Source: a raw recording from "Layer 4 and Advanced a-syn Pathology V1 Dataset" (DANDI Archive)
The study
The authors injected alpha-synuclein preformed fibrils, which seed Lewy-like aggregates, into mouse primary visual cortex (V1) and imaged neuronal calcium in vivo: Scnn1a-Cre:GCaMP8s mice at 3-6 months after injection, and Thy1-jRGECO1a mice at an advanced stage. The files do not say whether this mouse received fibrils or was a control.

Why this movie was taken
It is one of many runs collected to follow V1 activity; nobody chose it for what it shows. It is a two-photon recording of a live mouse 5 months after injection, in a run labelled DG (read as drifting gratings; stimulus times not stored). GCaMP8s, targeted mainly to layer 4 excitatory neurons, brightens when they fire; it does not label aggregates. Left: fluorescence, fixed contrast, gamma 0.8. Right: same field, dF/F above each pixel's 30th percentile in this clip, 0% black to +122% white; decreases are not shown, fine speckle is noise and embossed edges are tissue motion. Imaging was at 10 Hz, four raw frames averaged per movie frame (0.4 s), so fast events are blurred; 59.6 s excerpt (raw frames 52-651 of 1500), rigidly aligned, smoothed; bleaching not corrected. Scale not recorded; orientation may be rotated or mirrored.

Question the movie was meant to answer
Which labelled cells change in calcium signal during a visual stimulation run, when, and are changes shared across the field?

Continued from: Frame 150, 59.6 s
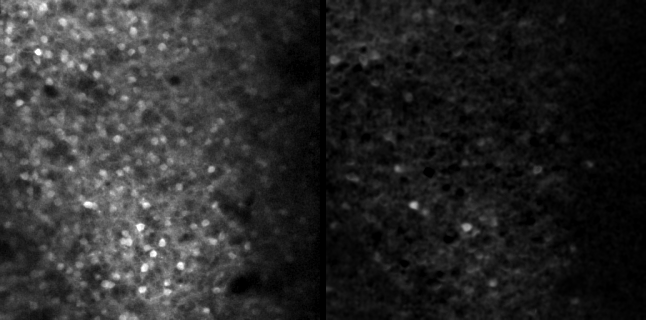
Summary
Layer 4 excitatory neurons of mouse V1 generally receive thalamic and recurrent input, with inhibition limiting how many fire. Here, scattered neurons activated in changing, partly overlapping subsets. About 30-40 strong cells were active for the first 6 s, and roughly 60% of the starting set was still active near 5 s. Their number fell to about 13 by 6.4 s and mostly stayed lower, with partial recruitment near 23-25 and 40-42 s and only one to three after 51 s.

Some neurons rose and faded within a few seconds; others stayed active much longer, probably through repeated firing: a mid-field cell from 35.2 to about 43 s, and a tapered cell from 51.6 s to the end. Neighbours often followed different courses, though small groups rose together at 4.4 and 39.2 s.

Shared signal rose and fell across neuropil and somata about every 4 s, with a fairly stable phase through the clip. Lows near 6.4, 10.4, 14.0, 26.8, 34.8, 38.4, 42.4, 46.8, 50.4, 54.8 and 58.0 s alternate with rises such as 2.0, 16.4, 28.0, 40.4, 47.6, 52.8 and 59.6 s. About three quarters of new somatic rises after 8 s fell in the rising or high part of this cycle.

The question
The movie answers this largely. Which cells change, and when, is clear for the strongest neurons: scattered somata at 0.0 s, a mid-field pair and a compact source at 15.6 s, upper- and mid-field neurons at 41.2 s, and lower- and mid-field neurons at 59.6 s. Strong somatic responses are not shared across the field, although small groups change together.

The neuropil change is shared, as the contrast between 29.6 and 59.6 s shows. Sub-pixel displacement is far too small to cause it, and it scales with tissue brightness, unlike added stray light. Its 4 s rhythm also appears in another grating run of this mouse and in one of two other mice, but not clearly in two spontaneous runs. A visually paced response is therefore the best reading; in other work, V1 neuropil responds to gratings more reliably than nearby somata, in layer 2/3 [PMC5519560]. Focus or excitation changes are not excluded. Without stimulus times, running or pupil records, no response can be tied to a particular grating. The clip gives no evidence about aggregates or fibril effects, and weak cells remain uncertain during displacement.

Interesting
1. Several neurons active at 0.0 s are active again at 41.2 s, including an upper-field cell, an adjacent pair toward the dim flank and a cell above that pair. They could share stimulus preference or recurrent input. Their recurrence is fairly clear; a functional ensemble is a guess. Test it with correlations across the full run against shuffled data, and with stimulus times.

2. Neuropil rises about every 4 s while many somata stay dark, as at 16.4 and 59.6 s. This could be subthreshold local drive, or activity of cells outside the plane, paced by the stimulus. The rhythm is fairly certain; its source is not. Test it with stimulus times, a blank-screen run, a calcium-independent second-channel label and multi-plane imaging.

3. The widely active set of the first 6 s is never matched again. This could be adaptation, a change in arousal or stimulus, or slow drift of the imaging plane. The drop is clear; its cause is unknown. Test it with the full run, running and pupil records, and a structural reference channel.

